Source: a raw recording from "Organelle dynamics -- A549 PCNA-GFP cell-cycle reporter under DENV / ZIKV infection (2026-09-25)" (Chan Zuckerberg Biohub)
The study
Live A549 human lung adenocarcinoma cells, endogenously tagged with PCNA-GFP, were left uninfected (well C2) or infected with dengue (C3) or Zika (C4) virus at MOI 5, 70,000 cells seeded per well, and imaged in 3D on the mantis correlative label-free and light-sheet microscope.

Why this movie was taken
It is one of 33 fields of dengue well C3, part of a systematic collection on organelle and cell-cycle dynamics under infection; it was not chosen for what it shows and may be uneventful. Left panel: PCNA fluorescence (white), a reporter of DNA replication foci in S phase. Right panel: label-free phase of the same field, one plane. No channel reports which cells are infected. 91 frames, 30 min apart, from 3 to 48 h after infection; 0.227 µm per pixel. Fluorescence is a projection that may not span the cells' whole depth, shown with gamma 0.55 and fixed contrast; the brightest parts can saturate. Bleaching, drift and focus are uncorrected. Fields of one well can overlap, so they are not independent replicates.

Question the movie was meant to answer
How, if at all, do PCNA signal, cell-cycle behaviour and cell appearance change over time in a culture exposed to dengue virus?

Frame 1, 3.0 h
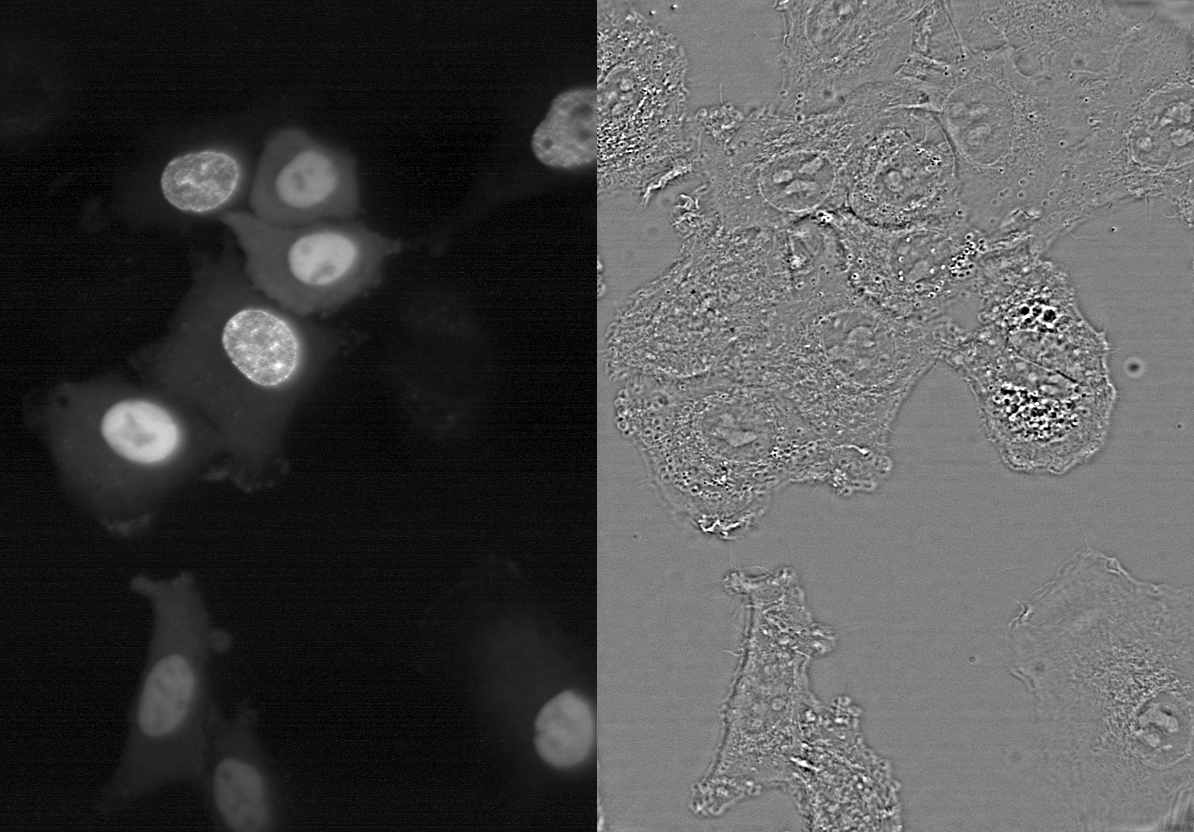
These A549 cells sit at different points of an unsynchronised cell cycle, and PCNA-GFP shows who is copying DNA. PCNA is a sliding clamp that tethers polymerases to DNA. It is diffuse in the nucleus outside S phase and gathers into foci where replication forks cluster. Two nuclei in the upper cluster are clearly in S phase: their PCNA is granular, with foci along the nuclear rim and in interior patches, which suggests mid S, when peripheral and perinucleolar chromatin is typically copied. Neighbouring nuclei have smooth PCNA with dark, excluded nucleoli, fitting G1 or G2; the brightest smooth one is perhaps G2, but one frame cannot decide. Several cells visible in phase have little or no nuclear PCNA signal, including one packed with dense droplets or vacuoles, so they may be quiescent or poorly tagged.

Dengue is an RNA virus that replicates on ER membranes and needs no host DNA synthesis, so the test is whether infection indirectly alters S-phase entry, division or survival. At 3 h, virus would be expected to have only recently entered and begun translation. The cells are spread, with ruffled margins and intact nuclei. The droplet-filled cell cannot be attributed to virus, because infection is unmarked and this is the starting state.

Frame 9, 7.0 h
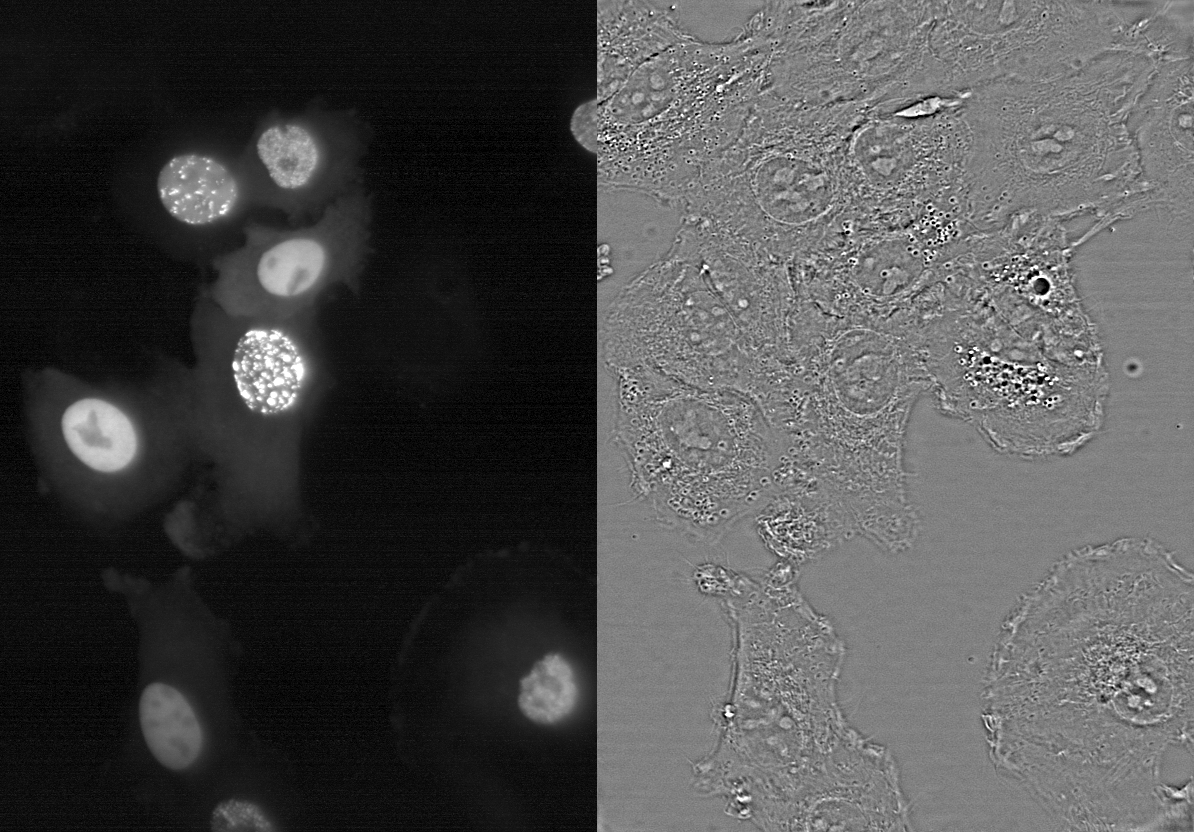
DNA replication is running forward in these cells. The two nuclei already in S phase have moved from mid to late S: their fine granular PCNA, with foci along the rim, gathers into coarser, brighter foci, most sharply after about 5.5 h. The upper one now has only scattered foci over diffuse PCNA, so it is probably furthest along, with late-replicating heterochromatin being copied and unloaded clamps returning to the nucleoplasm.

Other cells have started S. The smooth nucleus beside it became granular between 3.0 and 3.5 h, as did that of the large spread cell, and the lowest nucleus is granular by 7 h, so all three were in G1. In the first, cytoplasmic PCNA faded as foci formed, perhaps through nuclear import and chromatin loading. The two brightest smooth nuclei stay smooth, leaving G1 or G2 open.

No cell divides or dies. Exposure to dengue has not blocked S entry or progression in these cells, though whether they are infected is unknown.

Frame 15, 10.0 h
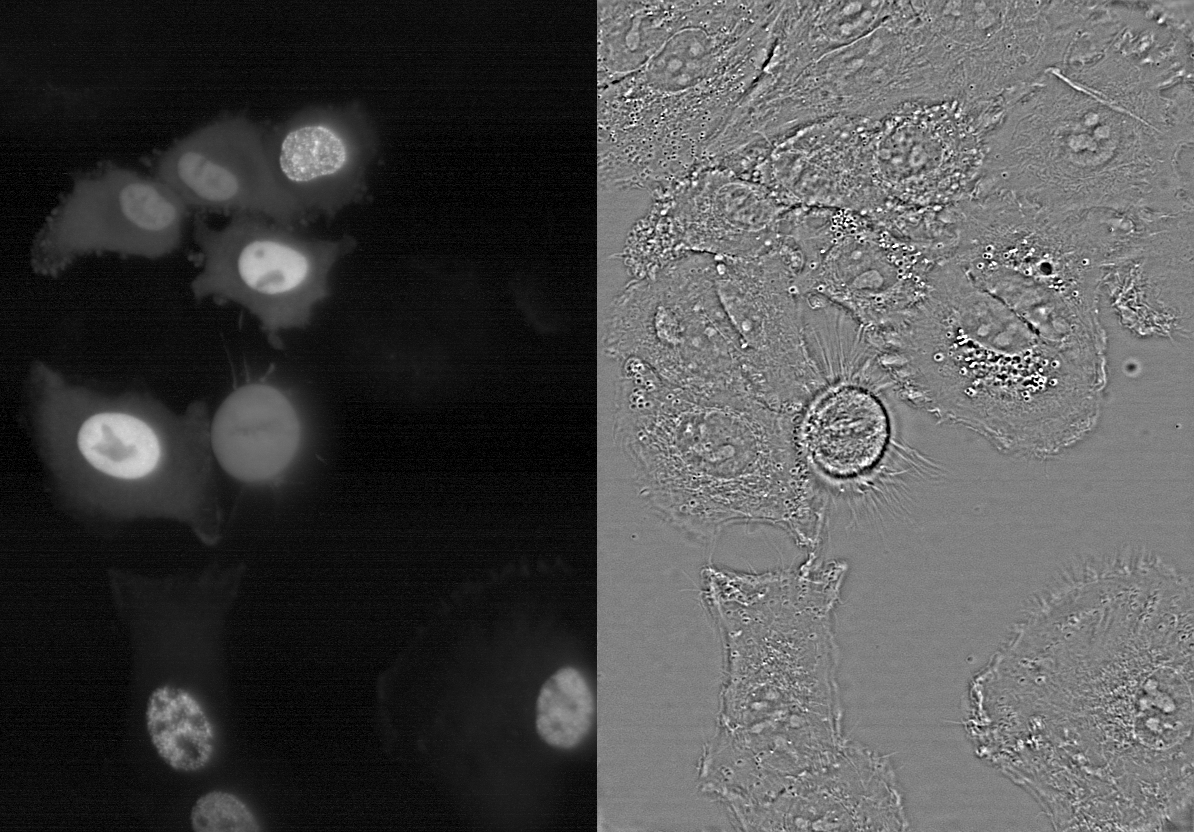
The two cells in late S have completed replication and gone into mitosis, so exposure to dengue has not stopped them at the G2/M boundary. The upper one lost its last PCNA foci by 7.5 h as clamps came off finished DNA. It rounded by 9.0 h, PCNA spreading through the cell as the nuclear envelope opened, and by 9.5 h was two flattening daughters with dim PCNA in re-formed nuclei. The lower cell's foci thinned at 7.5 h and were essentially gone by 8.0–8.5 h. At 10.0 h it is round, held by retraction fibres, with a PCNA-poor bar that is probably the metaphase plate. G2 thus lasted only about 1.5–2 h in both.

The two bright smooth nuclei have stayed smooth for 7 h, so an ordinary G2 as short as this is unlikely. G1, or a prolonged G2, fits better. The smooth nucleus of the elongated cell gained foci by 9.0 h, so it was in G1 and has entered S. The upper right nucleus is still replicating. No cell dies.

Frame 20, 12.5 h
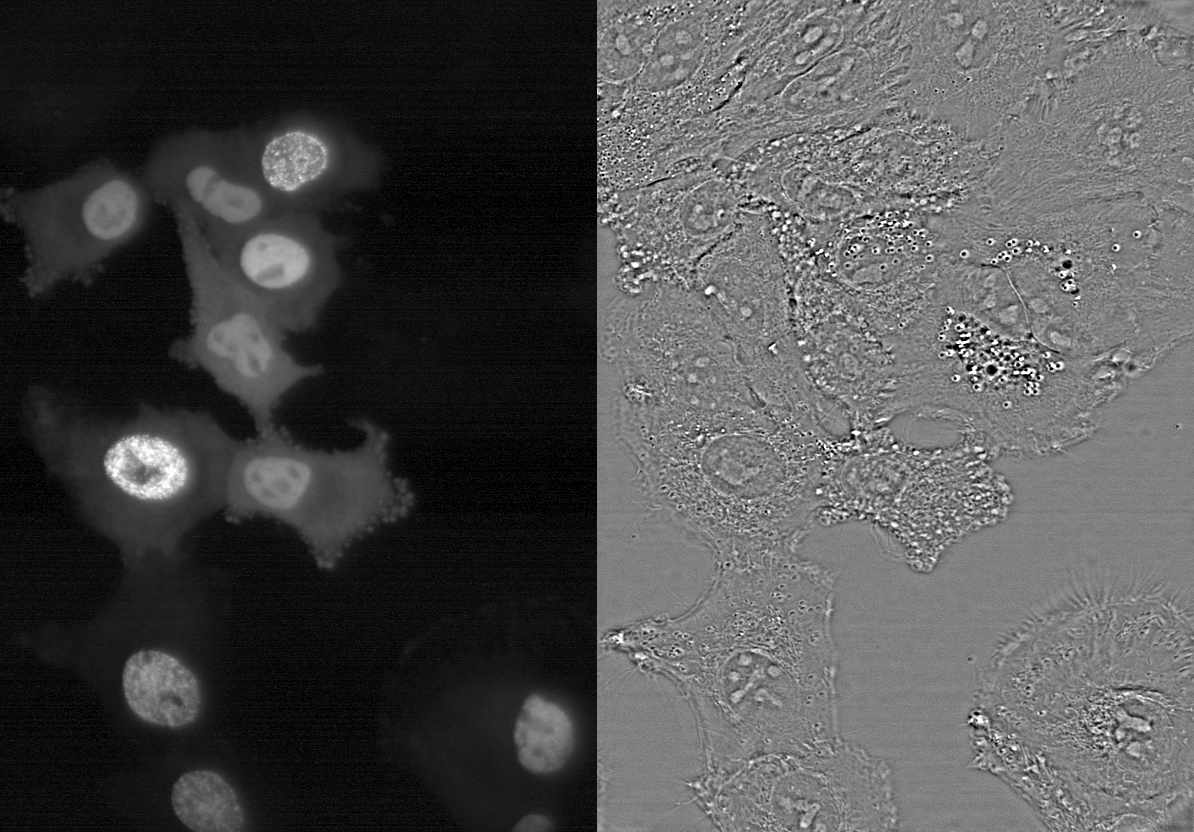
The second mitosis has succeeded and another cell has begun replicating DNA, so both division and S entry continue in this dengue-exposed culture. The metaphase cell became two daughters by 10.5 h. Blebs, probably cortical contractility during post-mitotic spreading, cover them at first, and they then flatten. PCNA reconcentrates in their nuclei without foci, and clear dark nucleoli by 12.0 h suggest ribosome production is restarting in G1. In the earlier division, one daughter nucleus is cleft into two lobes by 12.5 h; this is probably a folded or lobed nucleus, not another division.

The large bright smooth nucleus to the left gained foci at 10.5 h, and they brightened and coarsened by 11.0–11.5 h as more clamps loaded. That rules out prolonged G2: it was in G1. The other bright smooth nucleus is still focus-free after 9.5 h. The upper right nucleus has stayed in S for about 9 h, compatible with a normal S phase. No cell dies.

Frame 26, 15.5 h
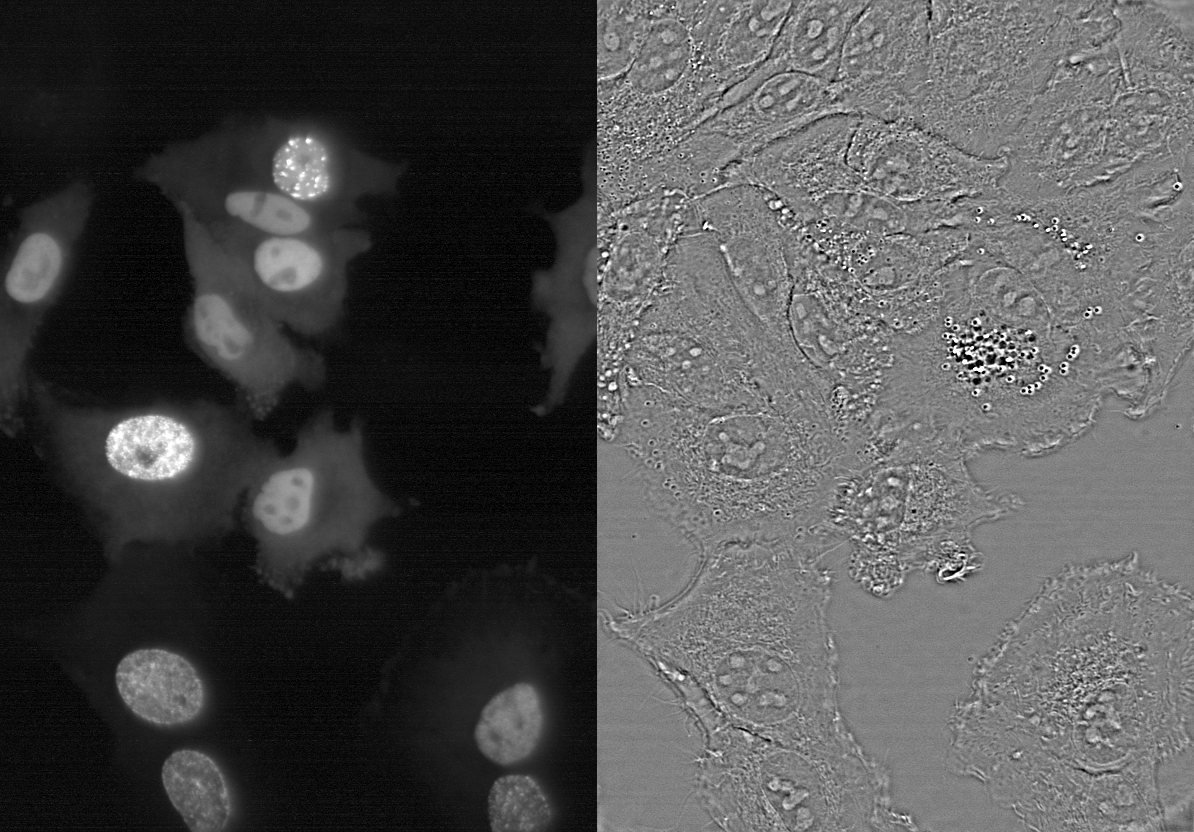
Replication is nearing its end in the upper right nucleus, whose S phase has run about 12 h. Its granular PCNA gathered into coarse, bright foci between 14.0 and 15.0 h. By 15.5 h only scattered large foci remain over a diffuse pool, which fits late-replicating heterochromatin being copied while finished regions unload their clamps. The large left nucleus, about five hours into S, still has dense foci, including along its rim.

Cells without detectable PCNA-GFP are also cycling. Near the upper right, one is round with retraction fibres at 13.5 h and appears as two flattening daughters at 14.0 h. A rounded pair at the top at 14.0 h is probably another division. This corrects my suggestion that such cells may be quiescent: weak tagging fits better.

The other bright smooth nucleus stays focus-free after 12.5 h, as do the new daughters, consistent with G1. The cleft nucleus remains one lobed body. No cell visibly dies, so dengue exposure has not stopped proliferation across this field.

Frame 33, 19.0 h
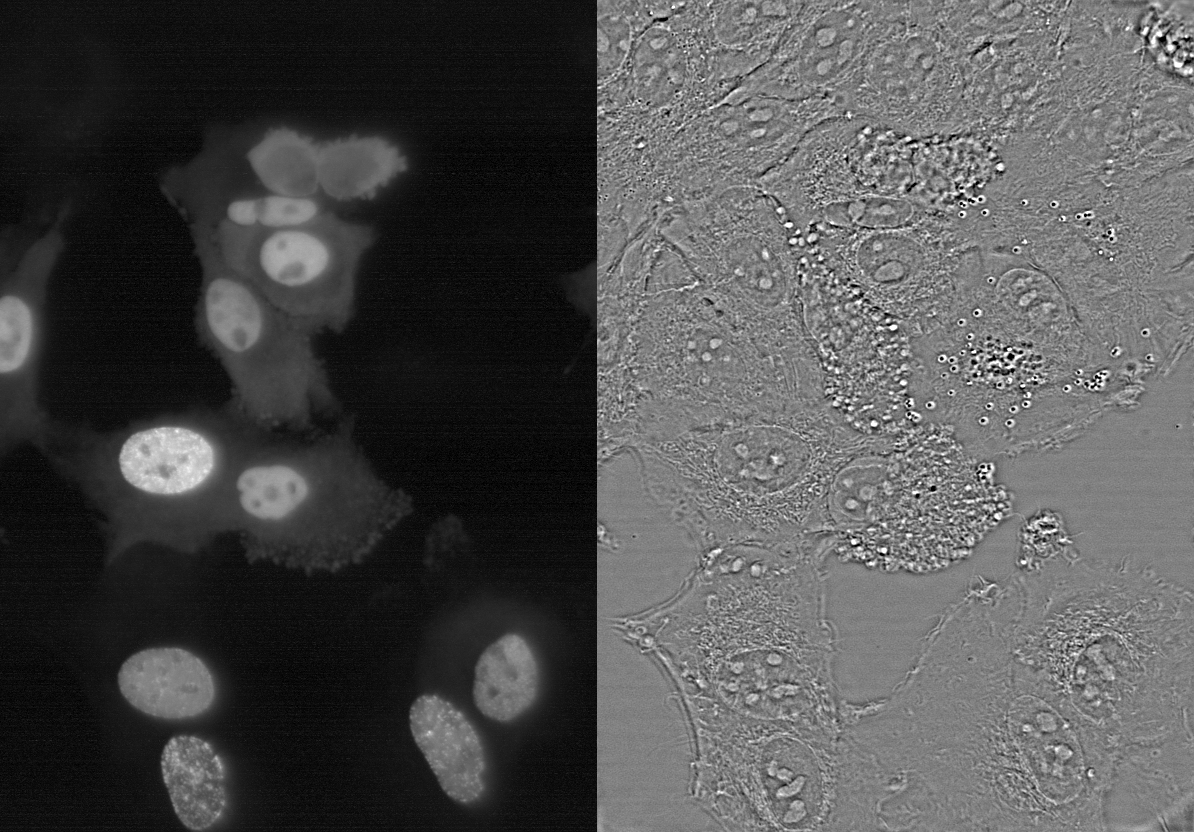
The upper right nucleus has finished replication and its cell has divided. Its coarse PCNA foci were gone by 16.0 h as clamps left finished DNA. The nucleus stayed smooth while the cell rounded at 17.0 h, and two daughters were present by 18.0 h. G2 was therefore short again, at most about two hours. The daughters now bleb as they spread, with PCNA still dim and diffuse. An untagged cell rounded at the top at 16.0 h, probably another mitosis.

The large left nucleus, over eight hours into S, lost interior contrast from 17.0 h but keeps many foci, especially near its rim. The large lower-left nucleus had clear foci at 18.0 h but looks nearly smooth at 19.0 h; it may be leaving S, or its foci may lie out of focus. The lowest has coarser foci. The large spread cell that entered S at 3.5 h has shown only a faint nuclear mottle since about 9 h, so its phase is unclear. A second tagged cell, its nucleus full of foci, has moved in beside it.

Two cells in G1, probably the 10 h daughters, are covered in blebs from about 16.5 and 18.0 h. PCNA-filled buds at their margins favour blebs over vacuoles. Post-mitotic spreading alone no longer explains this so late; altered cortical contractility or infection stress is possible. Their intact nuclei and nucleoli argue against apoptosis so far. A refractile, blebbed untagged body at the upper right border at 19.0 h may be a dead cell.

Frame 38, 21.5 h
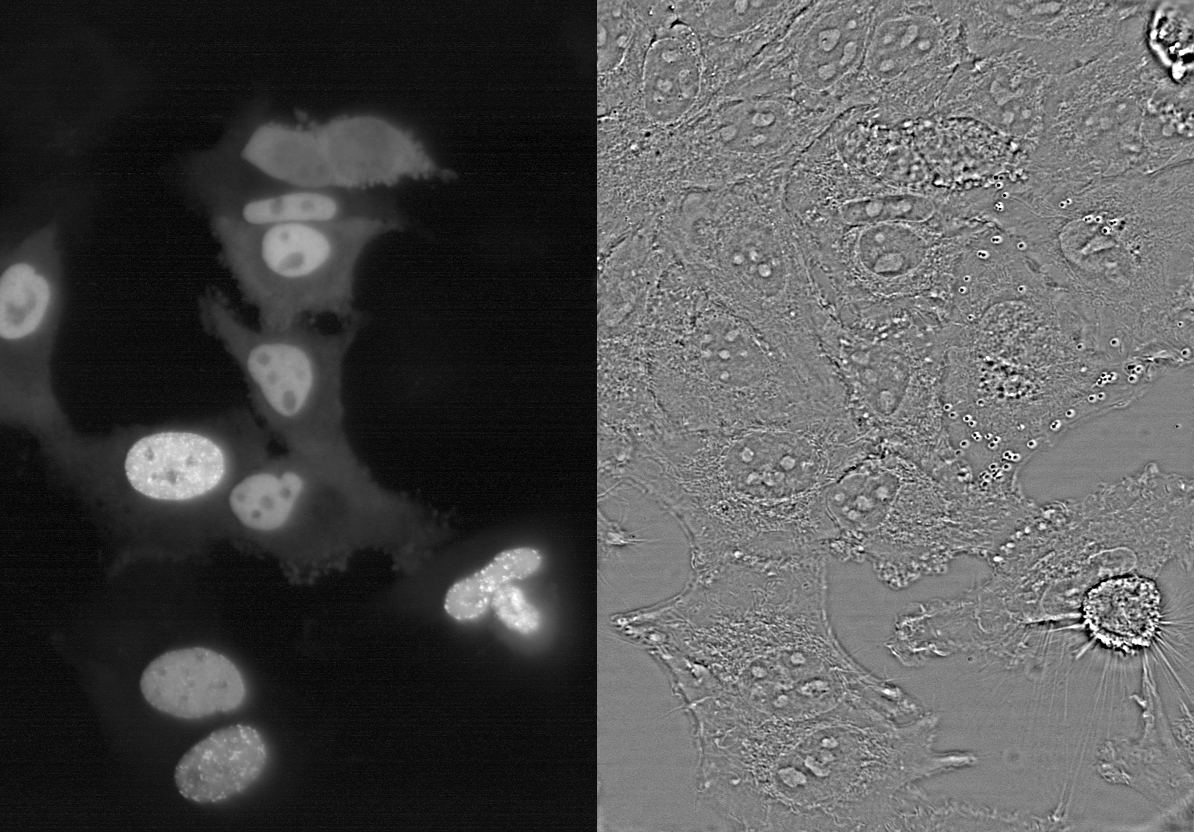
The large spread cell at the lower right suddenly loses its shape and contracts, while the tagged cell beside it stays spread. Their two nuclei came together from 19.5 h but belong to separate cells: the neighbour moved in from below, and its elongated nucleus carries clear PCNA foci. By 21.5 h the spread cell is a round, blebbed body on long retraction fibres, and its PCNA is folded, bright and still confined to the nucleus, so this is not ordinary mitotic rounding. Abrupt contraction or detachment fits, possibly early death; the brightening is probably compaction and thickness rather than new loading. Its nucleus had only a faint mottle for hours beforehand, so it may have been in slow or stalled S, or past S.

Blebbing has largely subsided in the two G1 cells, which flatten and keep clear nucleoli, so it was reversible and not a step toward death. The 18 h daughters still bleb, and their PCNA has barely reconcentrated after 3.5 h, slower than after the earlier division.

The large left nucleus remains in S after 11 h. The lowest nucleus had dense bright foci until 21.0 h and shows weaker ones at 21.5 h, while its neighbour stays nearly smooth without dividing.

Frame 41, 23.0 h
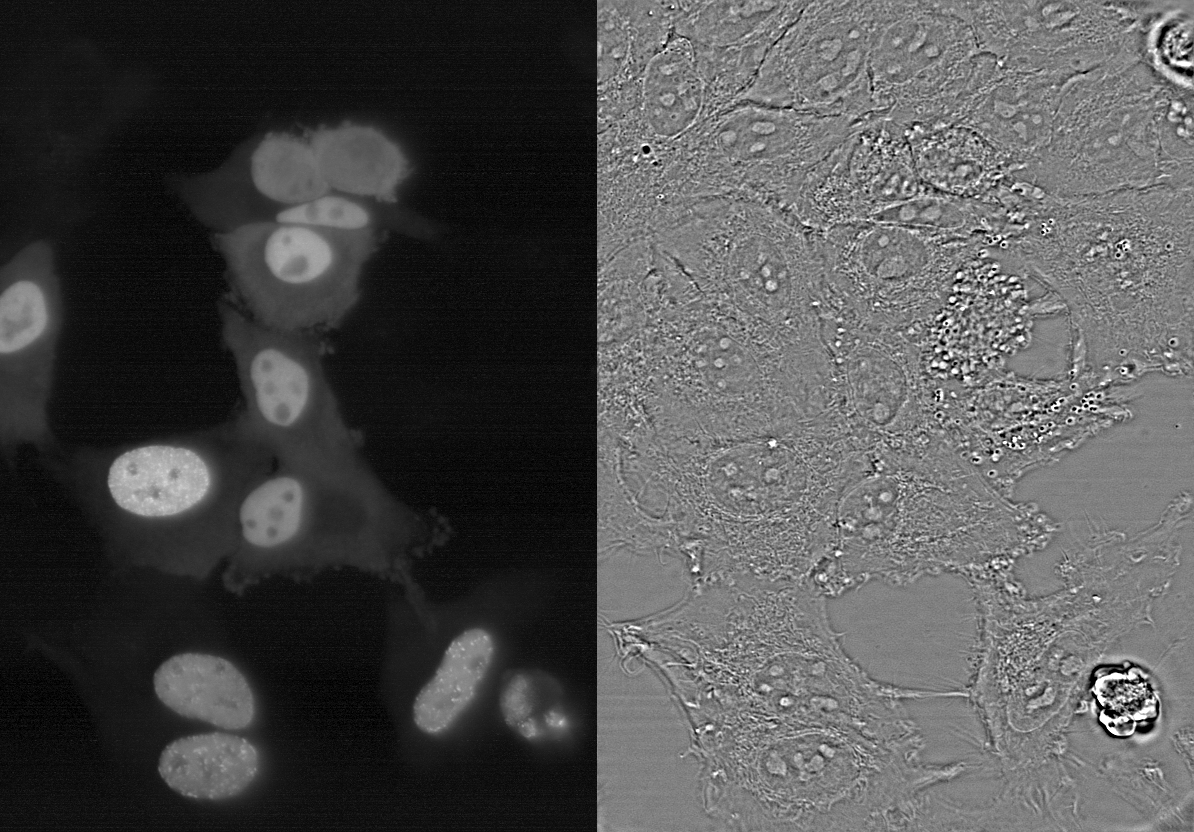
The large spread cell has died while its replicating neighbour survived. By 22.5 h the two nuclei part: the neighbour's stays intact, with many PCNA foci in a spread cell, while the other breaks into clumps inside a small rounded, blebbed body that is still compact at 23.0 h. This fits apoptosis, though no caspase or DNA marker confirms it. The dead cell entered S at 3.5 h and had lost clear foci about 12 h before it collapsed without ever dividing, so whether it died in a stalled S or after S is uncertain. Dengue infection, replication stress or ordinary culture death could each be the cause.

The droplet-filled, weakly tagged cell seen since the start rounds at 22.0 h with retraction fibres. By 22.5 h two bodies occupy its place, one blebbing and one still carrying droplets, so it has probably divided; its droplets did not prevent mitosis. Death and division therefore coexist here.

The 18 h daughters are flattening, and their PCNA now stands out modestly in nuclei, so recovery is slow rather than failed. The large left nucleus remains in S after 12.5 h, and the lowest still has foci beside its nearly smooth neighbour.

